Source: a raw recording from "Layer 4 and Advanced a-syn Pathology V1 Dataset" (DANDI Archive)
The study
Alpha-synuclein preformed fibrils, which seed Lewy-like aggregates, were injected into mouse primary visual cortex (V1), and neuronal calcium was imaged there in vivo: in Scnn1a-Cre:GCaMP8s mice 3-6 months after injection, and in Thy1-jRGECO1a mice at a later stage.

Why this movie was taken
It is one of many runs collected to follow layer 4 activity. This is a spontaneous run, with no visual stimulus noted, in a live mouse 5 months after injection; the file does not say whether it received fibrils or was a control. Two-photon imaging shows GCaMP8s, targeted mainly to layer 4 excitatory neurons, brighter when they fire; aggregates are not labelled. Left: fluorescence, fixed contrast. Right: dF/F in the same field against each pixel's 30th percentile in this clip, 0% black to +78% white; fine speckle is noise, embossed edges are tissue motion. The clip is 150 frames over 59.6 s (raw frames 963-1562 of 3000 at 10 Hz, 4 averaged per frame), so faster events are blurred. Frames were rigidly aligned and smoothed; bleaching is uncorrected. Scale not recorded; the view may be rotated or mirrored.

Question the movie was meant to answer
Which cells in this field change in fluorescence without a noted stimulus, when, and are the changes isolated or shared?

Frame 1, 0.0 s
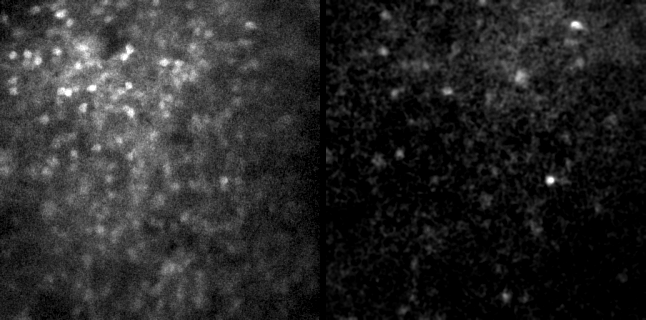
Layer 4 excitatory neurons in mouse V1 are the main cortical recipients of visual input from the thalamus, and they also excite one another and drive layer 2/3. When one fires, calcium enters through voltage-gated channels, and GCaMP8s in the cell body brightens, then dims as calcium is pumped out. With no stimulus noted, activity here would come from ongoing thalamic and recurrent cortical drive, shaped by arousal and local inhibition. The run asks which cells become active spontaneously, and whether alone or together. Seeded alpha-synuclein could disturb that balance, but this animal's treatment is unknown and aggregates are unlabelled.

At the start the population is mostly quiet, with a few scattered neurons active. One compact soma, standing apart from the densest group of labelled cells, is close to the top of the dF/F range, and a second, distant cell is also strongly raised; several others are weakly elevated. Most cells in the bright cluster sit near their own baseline, so their brightness probably reflects reporter expression, focus or steady calcium more than current firing. A faint, diffuse rise around part of the field may be neuropil, the mixed signal of dendrites and axons. One frame cannot show whether the active cells began together.

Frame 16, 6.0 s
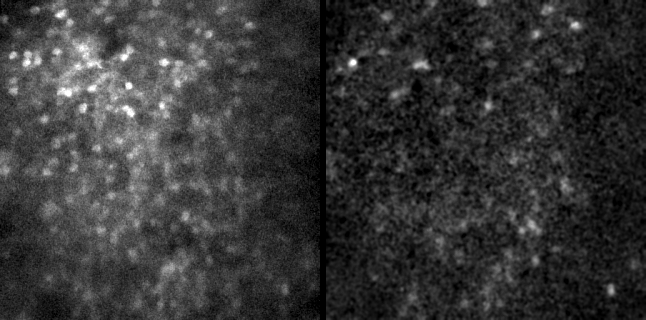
Spontaneous activity passes among small, changing sets of layer 4 neurons rather than recruiting the population. The isolated soma that was brightest at the start fades to about half by 1.6 s and keeps falling. GCaMP8s itself decays by half in roughly 0.1-0.2 s in mouse V1 (PMC10060165), so this cell's firing probably tapered off rather than stopping at once. By 3.2 s a different, widely spaced set is raised, including several neurons in the sparser tissue beyond the dense group. Their overlap suggests shared recurrent or thalamic drive, though chance coincidence is possible and the averaging hides exact onsets. Most weaken by 4.8 s, and at 6.0 s a neuron in the dense group is the strongest, with others newly raised nearby.

The second strongly raised cell noted earlier stays elevated throughout, suggesting repeated firing or persistently high calcium rather than one brief event. The diffuse signal dips across the field at 4.8 s and returns by 6.0 s; this could be neuropil activity following brain state, but a small focus shift would also dim cells and background together.

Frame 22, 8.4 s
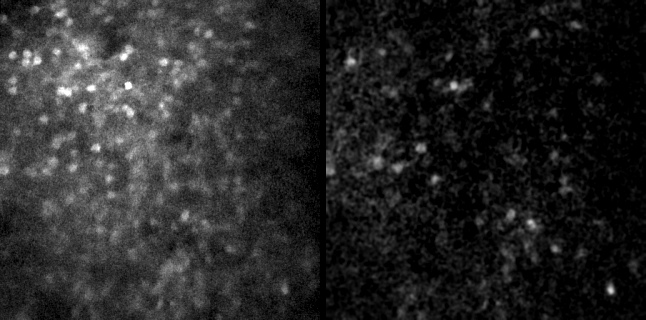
Layer 4 activity keeps moving between small sets of neurons, now with one clearly timed event. A bright neuron in the dense group begins to lift at 6.4 s, reaches the top of the dF/F range by 6.8 s, stays there to 7.6 s and is fading by 8.4 s. GCaMP8s decays within a fraction of a second, so a plateau of about 1 s suggests spiking that continued for that long rather than one short burst; clipping hides its true peak. The dense-group neuron that led at 6.0 s drops to about half by 6.8 s but stays moderately raised, so the two peak in turn without the first falling silent.

By 7.2 s three neurons beyond the dense group become raised together and stay so to 8.4 s, when a neighbour joins them. Shared input could explain this, but one coincidence cannot establish it. The distant cell active from the start weakens by 8.4 s, while another at the far edge of the field, climbing since about 4 s, becomes the strongest. Slow gains and losses like these suggest changing firing rates.

The diffuse signal strengthens after 6.0 s, then falls sharply by 8.4 s, most on the side away from the dense group. Several somata stay raised through that drop, so their signals are not simply neuropil. Reduced neuropil activity is plausible, but an uneven focus shift remains possible.

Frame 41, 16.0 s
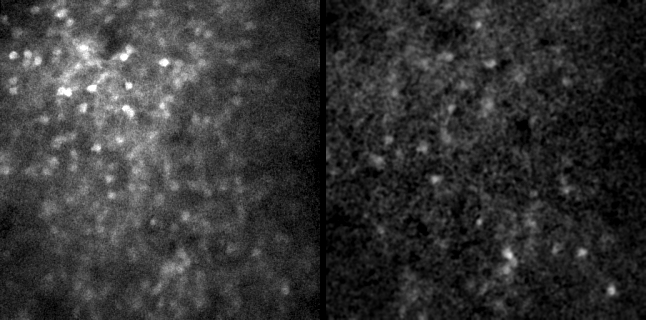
Spontaneous activity in layer 4 stays sparse, and leadership among the neurons keeps changing hands. The neuron that led at 7.2 s is back near baseline by 12.0 s, while a few dense-group neighbours keep returning as weakly raised, which suggests repeated firing or steadily high calcium. One of them strengthens by 12.8 s, holds to 13.6 s and weakens afterwards, a probable firing episode confined to that cell. By 16.0 s the strongest rise is in a close pair of somata in the sparser tissue.

The distant cell active from the start returns to near baseline and stays there. The far-edge cell that led at 8.4 s is weak at 10.8 and 12.0 s, then recovers by 13.6 s. It stays weak at 12.0 s although the background has partly returned, so its firing probably did fall.

Cells and background sink together, deepest around 10.4 and 14.8 s, and the background rises broadly by 15.6 s. Through these swings the pattern of labelled somata stays equally well defined, which argues against a large focus shift. Coherent neuropil activity, known from mouse V1 layer 2/3 over at least 200 um (PMC5519560), could do this, though a shared brightness change is not excluded.

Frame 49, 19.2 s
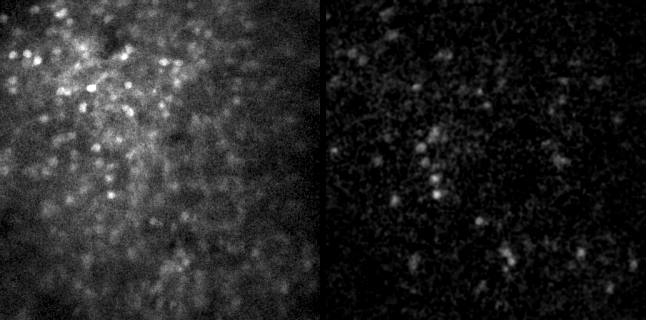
Several layer 4 neurons become bright together, but the tissue moves as they do, so this shared episode is less secure than it looks. Two well-separated neurons, each weakly raised at 16.0 s, become strong by 17.2 s, the close pair in the sparser tissue strengthens, and a dense-group cell joins. All remain high through 18.0 s, when another neuron rises sharply. Common recurrent or thalamic drive would explain such overlap across distant cells. However, edges streak at 16.4 s, and at 17.2-18.0 s about as many somata dim against their surroundings as brighten. Shared firing alone would mainly add bright cells; a slip of the imaging plane does both. Some cells more than double in brightness and peak at different moments, so firing probably contributes.

A string of close neighbours around one early leader is brightest at 18.4 s. By 19.2 s its end member is the strongest cell, not because it rises further but because it loses less than the others as the field dims. Slower clearance or continued spiking could hold it up; averaging prevents tracing any spread along the string.

The diffuse signal stays high during the episode, then collapses by 19.2 s, consistent with neuropil activity ending as the tissue settles.

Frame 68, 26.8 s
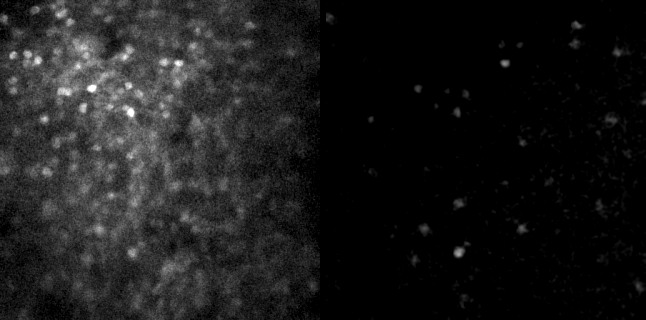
Layer 4 moves to a smaller, longer-lasting episode, interrupted by one strong firing event in a single dense-group neuron. The string of neighbours raised at 19.2 s weakens by 20.4 s and mostly stays weak at 21.6 s although the background has returned, so their firing probably did subside. A soma just beyond the string is strongly raised from 21.2 s. By 22.0 s a bright dense-group neuron becomes the strongest cell in the field and holds that level at 22.4 s while the background collapses around it, then fades by 23.2 s. Its rise against a falling background, with adjacent cells quiet, is convincing evidence of a burst.

A second soma near the first sparse-tissue leader, only weakly raised at 21.6 s, strengthens by 23.6 s and leads through 26.8 s as the first slowly fades. Both stay high for several seconds, far longer than GCaMP8s takes to decay, suggesting repeated firing. Other cells join from 24.4 s, and by 25.6 s the raised set includes neurons on the far side of the dense group. This staggered, widespread recruitment fits a renewed shared drive, possibly arousal-related, better than spread from the two leaders.

The background keeps swinging, collapsing at 20.4, 22.4-23.2 and 26.8 s. Neuropil or focus could cause this, but several somata outlast the last fall, supporting cell-specific activity.

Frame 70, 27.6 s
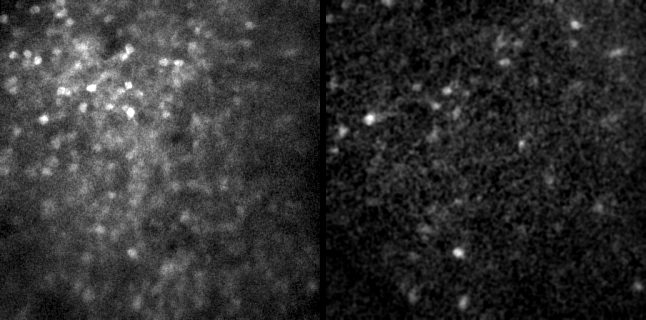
A new layer 4 neuron at the edge of the dense group becomes active, while much of the preceding set subsides. Barely above baseline at 27.2 s, it is the strongest cell by 27.6 s and also brightens in raw fluorescence. Its rise within one averaged frame fits a short burst of spikes. Two close dense-group neurons strengthen at the same time, as do a few distant cells, so this could be another brief shared input, though one frame cannot establish it.

The neuron that led at 26.8 s stays high through both the low background and its return, which strengthens the case for repeated firing. Some of its earlier partners fade even as the background recovers, so they are not simply following neuropil.

The diffuse signal stays low at 27.2 s and returns across the field by 27.6 s. Neuropil could rise with renewed drive, but a return to focus could also lift cells and background together; the edge neuron's much larger gain makes firing its likelier cause.

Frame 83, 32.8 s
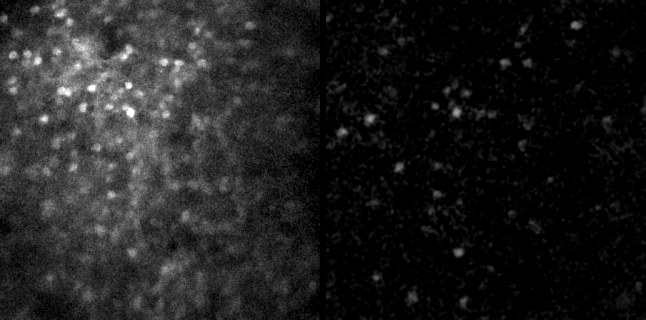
Layer 4 activity now centres on a knot of four close neurons in the dense group, which stay raised together but peak in turn. One leads at 28.4 and 29.2 s and weakens by 30.4 s, when a neighbour only modestly raised until late in the first one's turn is the strongest. Staggered bursts on top of shared excitation would explain this, from local recurrent connections or common thalamic input; averaging cannot separate them.

The edge neuron that fired at 27.6 s stays near its peak for about 3 s, to 30.4 s, and then declines over the next 2 s; the earlier long-lasting leader also dims slowly. These durations suggest sustained firing that tapers off rather than one brief burst. Away from the knot, a few neurons in the sparser tissue become raised from 29.2 s, a distant cell leads briefly at 31.2-32.0 s, and another appears by 32.0 s.

At 32.8 s the background collapses further than in the frames just before, yet the knot and the newest cell remain distinct. Their signals are therefore not just neuropil, although reduced neuropil activity and a focus shift both remain possible for the collapse itself.

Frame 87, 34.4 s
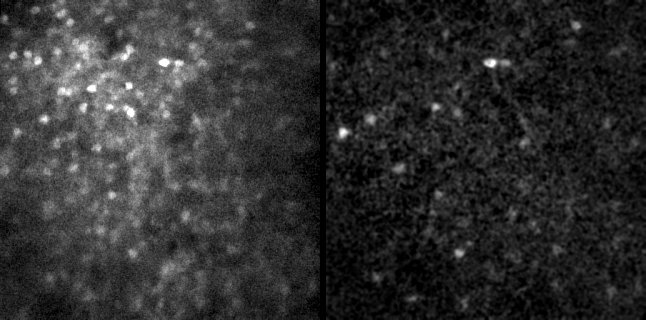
A single layer 4 neuron toward the sparser side of the dense group fires strongly while the knot of four subsides. It is near baseline through 34.0 s, then by 34.4 s it is close to the top of the dF/F range and clearly brighter in raw fluorescence. A rise that large within one averaged frame fits a burst of spikes. Its immediate neighbour was already weakly raised from 32.8 s and does not jump with it, so adjacent cells are not firing as a unit. A faint thin line from just below the bursting cell could be calcium in one of its processes, but one noisy frame cannot establish that.

The knot's leader weakens and its two upper members nearly disappear, while the fourth stays raised. Because the background has risen across the field by 34.4 s, falling calcium in those cells is more likely than a shared loss of signal. A neuron near the field's margin, raised throughout, strengthens again at 34.4 s, suggesting renewed firing. Two cells brightening together could still be coincidence.

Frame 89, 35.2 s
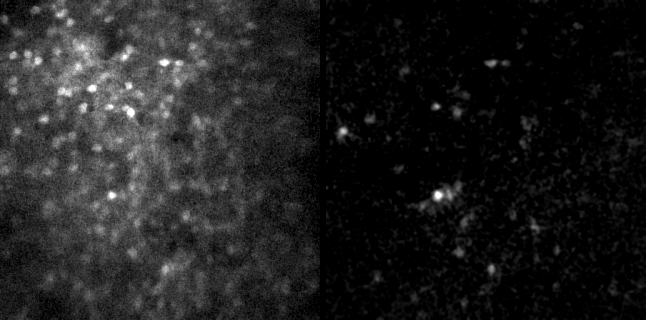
Layer 4 activity shifts to a neuron beyond the dense group, which fires while the cell that burst at 34.4 s recovers. The new leader is weakly raised at 34.4 s, strong by 34.8 s and stronger still at 35.2 s, also brightening in raw fluorescence. Its climb across two averaged frames suggests continued spiking. A patchy rise appears around it by 34.8 s and outlasts the surrounding background. Its uneven spread suggests locally active dendrites, axons or dim neighbouring somata, though out-of-focus light may contribute.

The earlier burst cell fades over 0.8 s, fitting calcium clearance. The thin line below it is no longer clear at 34.8 s while its soma is still bright, which weakens my suggestion of a calcium-filled process.

A dense-group neuron peaks briefly at 34.8 s, and the margin neuron stays high. The background collapses by 35.2 s, most around the dense group; reduced neuropil activity or a focus shift could explain it. The new leader rises against that fall, making its firing convincing.

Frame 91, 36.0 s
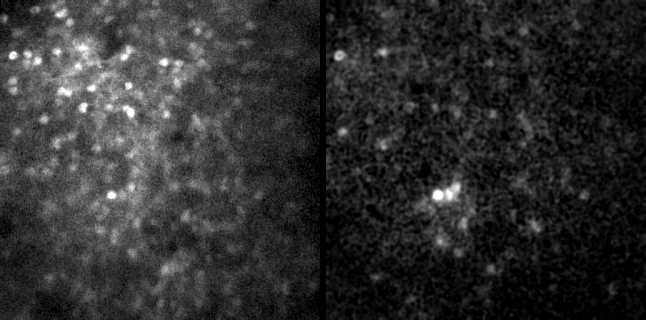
A local cluster of layer 4 neurons beyond the dense group becomes active together around the current leader. The patchy rise beside it at 35.2 s now resolves into two compact, strongly raised spots, so I favour dim neighbouring somata over the dendrites or axons I also suggested. A few weaker cells nearby are raised too. Recurrent excitation or shared thalamic input could recruit such neighbours. The leader and its neighbours dip together at 35.6 s, while the background is low, then rebound by 36.0 s as it returns; a focus shift may account for part of both, but they gain far more than the tissue around them, so renewed firing is likely.

Two neurons on the far side of the dense group also appear by 36.0 s. One forms a ring, as expected when GCaMP8s fills the cytoplasm but not the nucleus. Meanwhile, the cell that burst at 34.4 s reaches baseline and the margin neuron weakens despite the recovered background, so their calcium is probably clearing.

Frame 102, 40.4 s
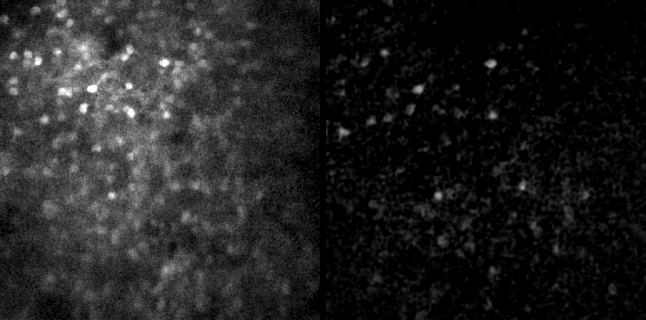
Layer 4 moves from a local cluster to its clearest shared episode so far. The leader and its close neighbours stay strong through 37.2 s. By 37.6 s the neighbours begin to weaken, while the leader holds to about 38.0 s, and neurons across the field rise, including one well to the side of the cluster, several in the dense group and one near the far margin. More distant cells join or strengthen by 38.4 s, as the cluster's neighbours become faint. Such scattered, near-simultaneous recruitment fits common thalamic or recurrent drive better than spread outward from the cluster. Unlike the episode at 17-18 s, somata brighten here with very few dimming and no streaking, so tissue motion is an unlikely cause and shared firing is more secure.

Most participants fade by 39.6 s even though the background rises, so their calcium is probably clearing as firing subsides. At 40.4 s the background collapses, yet two dense-group neurons stand out as the strongest. One was already rising at 39.6 s, peaks at 40.0 s and is easing; the other climbs to 40.0 s and holds. Both are too bright in the fluorescence panel to show a further rise, but keeping their level through the collapse makes cell-specific firing likely, whether neuropil or focus caused it.

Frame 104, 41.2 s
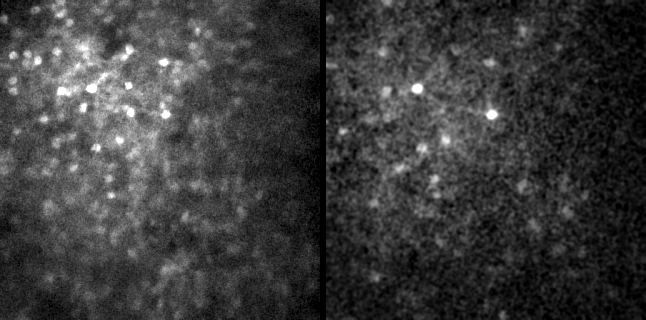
Two separated layer 4 neurons in the dense group now fire strongly together. One is a leader from 40.4 s, which holds its level at 40.8 s and then jumps. The other is only modestly raised through 40.8 s, but by 41.2 s it too is near the top of the dF/F range and clearly brighter in raw fluorescence. Such large rises within one averaged frame fit near-simultaneous spike bursts, perhaps from a shared input, though averaging hides their order and chance coincidence remains possible.

A loose group of neurons beyond this pair also becomes raised by 41.2 s, more weakly; one was faintly visible at 40.8 s. Meanwhile the other 40.4 s leader fades, and a dense-group cell just below the persistent leader drops to background level, so their calcium is probably clearing.

The diffuse signal recovers slightly at 40.8 s and broadly by 41.2 s. Neuropil activity or returning focus could lift the weaker cells, but not the pair's much larger gain while neighbours fall.

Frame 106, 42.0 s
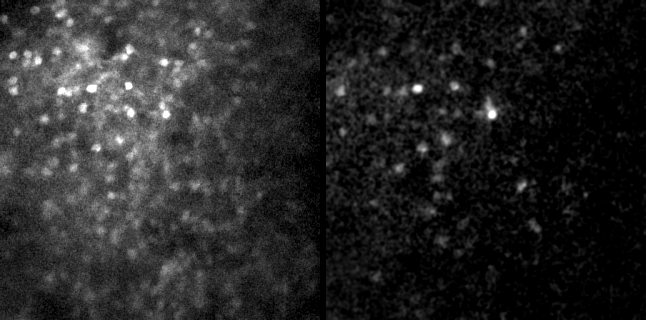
The two dense-group layer 4 neurons hold high calcium after their near-simultaneous rise, while a third cell between them fires more briefly. That cell is at background at 41.2 s, forms a clear ring at 41.6 s and weakens by 42.0 s. It joins as the surrounding signal is falling, so a spike or short burst is likely, perhaps from the same drive that recruited the pair. Both leaders remain near the top of the dF/F range, where clipping hides whether they are still firing or only clearing calcium slowly.

A tapering signal appears above one leader by 41.6 s and persists at 42.0 s. It could be calcium in a proximal dendrite, but a small separate spot there in raw fluorescence makes a dim neighbouring soma at least as likely.

The diffuse signal falls sharply by 42.0 s, most in the sparser tissue. Several members of the loose group stay distinct, so they were not just lifted by the background at 41.2 s. Reduced neuropil activity or an uneven focus shift could explain the fall.

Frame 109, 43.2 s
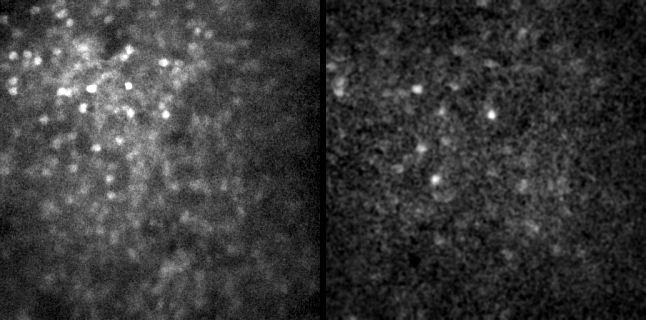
A layer 4 neuron that has been active before fires again as the preceding pair's calcium declines. This cell, on the side of the dense group toward the sparser tissue, was one of the early leaders at 17.2 s and belonged to the loose group at 41.2 s. It fades almost to background by 42.8 s, then jumps by 43.2 s to become one of the strongest and stands out as a compact soma in raw fluorescence. The background recovers in the same frame, but the cell gains far more than its surroundings, so a spike burst is likely. Its return with different partners suggests that one neuron can join several groupings within a minute. A faint arc beside it could be a dim neighbouring soma.

Both members of the pair dim by 42.8 s, and at 43.2 s neither stands out as strongly as before although the background is much higher. They probably fired less and are clearing calcium. The third cell and several loose-group neurons fade too, so the recovery is not lifting every cell.

The tapering signal above one leader becomes a rounded spot at 42.4 s and is nearly gone by 43.2 s while that leader stays bright. This favours a neighbouring soma over a dendrite. Returning neuropil activity or focus could explain the broad rise.

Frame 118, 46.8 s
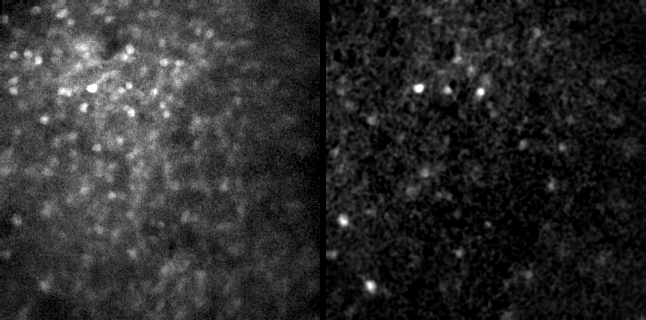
Layer 4 neurons in the dense group fire in overlapping turns, but the tissue starts to move and blurs the later part of the sequence. One member of the pair that led at 41.2 s, only moderately raised at 44.4 s, returns to the top of the dF/F range by 44.8 s as the background falls, so renewed firing is likely. By 45.6 s two others have become strong, one of them its close neighbour, and both are fading by 46.4 s. A third cell in line with the first two appears abruptly at 46.0 s. The order could suggest local recruitment, but shared drive with staggered spiking fits as well.

The neuron that fired at 43.2 s stays high to 44.4 s and then fades, probably clearing calcium. Other cells in the sparser tissue take brief turns.

From 44.8 s the labelled pattern changes from frame to frame, the whole image loses sharpness at 46.4 s, and soma-sized dips open in the dense group. The first neuron's dip at 46.4 s and rebound at 46.8 s can therefore be blur rather than a pause in firing. The in-line cell and two well-separated cells in the sparser tissue all appear within 0.8 s of each other during this movement, so a shift of the imaging plane may have revealed them and their firing is uncertain.

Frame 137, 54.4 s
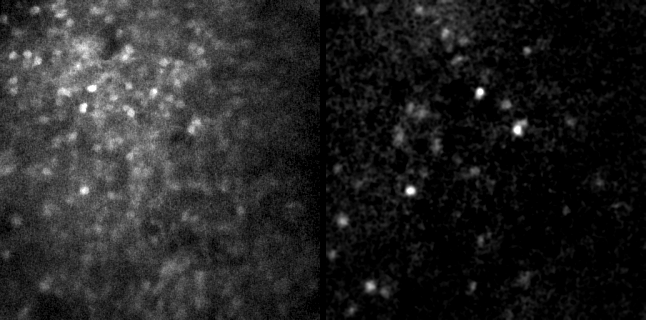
After the movement near 46 s, a few separated layer 4 neurons stay bright for seconds, and part of this persistence probably comes from viewing a slightly different plane of tissue. The labelled pattern does not return to its earlier form: many somata are now dimmer against their surroundings than before, while others stand out that were barely visible. The in-line dense-group cell that appeared at 46.0 s keeps an almost constant level to 54.4 s. Continuous firing could do that, but so could a bright soma brought into focus. The two sparse-tissue cells that appeared with it stay raised through the background falls at 48.0, 49.2 and 53.2 s and weaken by 54.4 s, and the same doubt applies to them. The dense-group neuron that rebounded at 46.8 s fades by 49.2 s.

Two neurons change more gradually, which a single plane shift explains less well. A soma beyond the dense group climbs from 48.4 s, strengthens to 52.0 s and remains high at 54.4 s. One of two adjacent cells at the dense group's edge follows, weakly raised at 50.0 s and a leader by 54.4 s. Their separate build-ups favour repeated firing with different histories, although slow focus drift could contribute.

Other neurons, including one far out at 50.4 s and a small dense-group set at 52.0 s, rise more briefly.

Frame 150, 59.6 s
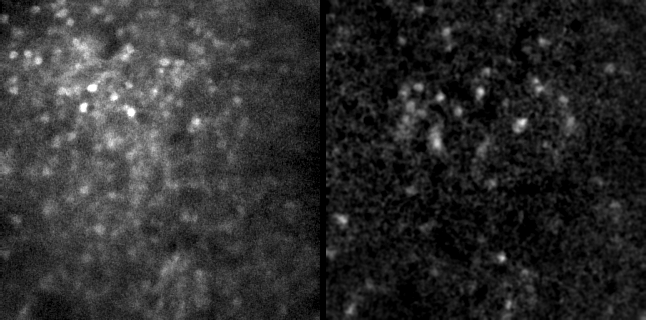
The long-lasting layer 4 signals fade one by one as weaker activity appears in other neurons, still within the displaced view of the tissue. The soma beyond the dense group dims from 54.4 s and is nearly gone by 58.8 s, although the background recovers after a collapse at 55.2 s, so its calcium is probably clearing. The constant dense-group cell holds until 58.8 s, then weakens. In the adjacent pair, the second cell has been climbing, matches the first by 56.0 s and outlasts it, suggesting separate firing under partly shared drive. The clearest new event is in the sparser tissue, where a neuron jumps from near baseline by 55.6 s and decays over the next 2 s, fitting a burst and calcium clearance.

Another dense-group neuron peaks around 56.8-58.0 s, one farther off strengthens at 56.8 s, and an elongated patch builds slowly to 59.6 s; it could be overlapping somata or a soma with a process. Soma-sized dips multiply after 56 s, so continuing focus drift probably shapes these gradual exchanges.

Across the clip, spontaneous activity is sparse: mostly individual turns, with one well-supported shared episode near 38 s and one near 17-18 s that coincides with tissue motion. Without treatment identity, none of this can be attributed to alpha-synuclein.

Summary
Layer 4 excitatory neurons receive thalamic input and excite one another. Firing admits calcium, and GCaMP8s brightens quickly and dims as calcium is cleared. Over 59.6 s, spontaneous activity stayed sparse and moved between small sets of neurons. An isolated soma, strong at 0.0 s, faded to half by 1.6 s; a dense-group neuron reached the top of the range at 6.8-7.6 s and then decayed, and another fired strongly at 22.0 s. Separated neurons became bright together at 17.2-18.0 s, during tissue motion, and again at 37.6-38.4 s, when motion was small, probably through shared thalamic or recurrent drive. Between these episodes, two neurons held high calcium for seconds (21.6-26.8 s), a knot of four peaked in turn (28.4-32.8 s), and a local cluster formed around one leader (34.8-37.2 s). Two separated dense-group neurons rose almost together by 41.2 s. From about 46 s the tissue moved and the imaged plane appears to have shifted lastingly; a few cells then stayed bright, and most weakened by 59.6 s. The diffuse signal swung repeatedly throughout.

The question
Partly answered. Many individual somata changed without a noted stimulus. The clearest isolated rises are at 6.8, 22.0 and 34.4 s, when adjacent cells did not follow. Shared activity is best supported at 37.6-38.4 s across distant cells, when 24 of 212 measured somata brightened and 4 dimmed; at 36.0-37.2 s within one neighbourhood; and at 41.2-42.0 s in the separated pair. At 17.2-18.0 s about as many somata dimmed as brightened, so a plane shift may account for part of that episode. Rises against a falling background (22.0, 35.2 s) are the safest evidence of firing. Least certain are the field-wide swings and the cells that appeared at 46.0-46.8 s and stayed. Averaging over 0.4 s hides firing order, clipping hides true peaks, and cells active for most of the clip would be underestimated by the percentile baseline. Fibril effects cannot be judged.

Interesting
First, some neurons return with different partners. What appears to be the same neuron leads at 19.2 and 35.2 s, with a string of neighbours first and mainly different neighbours later, and an early leader at 17.2 s fires again at 43.2 s. They could belong to overlapping local ensembles. I am fairly confident of their identity, but not of the ensembles. Tracking cells across all 3000 raw frames and testing co-activity against time-shifted data would help; holographic stimulation of one such cell could test whether it recruits neighbours.

Second, some neurons stay high for seconds. GCaMP8s decays by half in roughly 0.1-0.2 s in mouse V1 (PMC10060165), so I favour repeated firing at 21.6-26.8 s, with moderate confidence. At 46-58.8 s a changed imaging plane is at least as likely for the cells that appeared abruptly. Targeted electrical recording and imaging of several planes would separate these.

Third, the diffuse signal swings across the field and only sometimes accompanies somatic episodes. Cells and background rise and fall in near proportion, yet the pattern of labelled somata does not degrade with the swings, which makes focus shifts a less likely main cause. Coherent neuropil activity linked to brain state is plausible, but a shared brightness change is not excluded. A calcium-independent structural marker, with pupil and running measurements, would distinguish them.

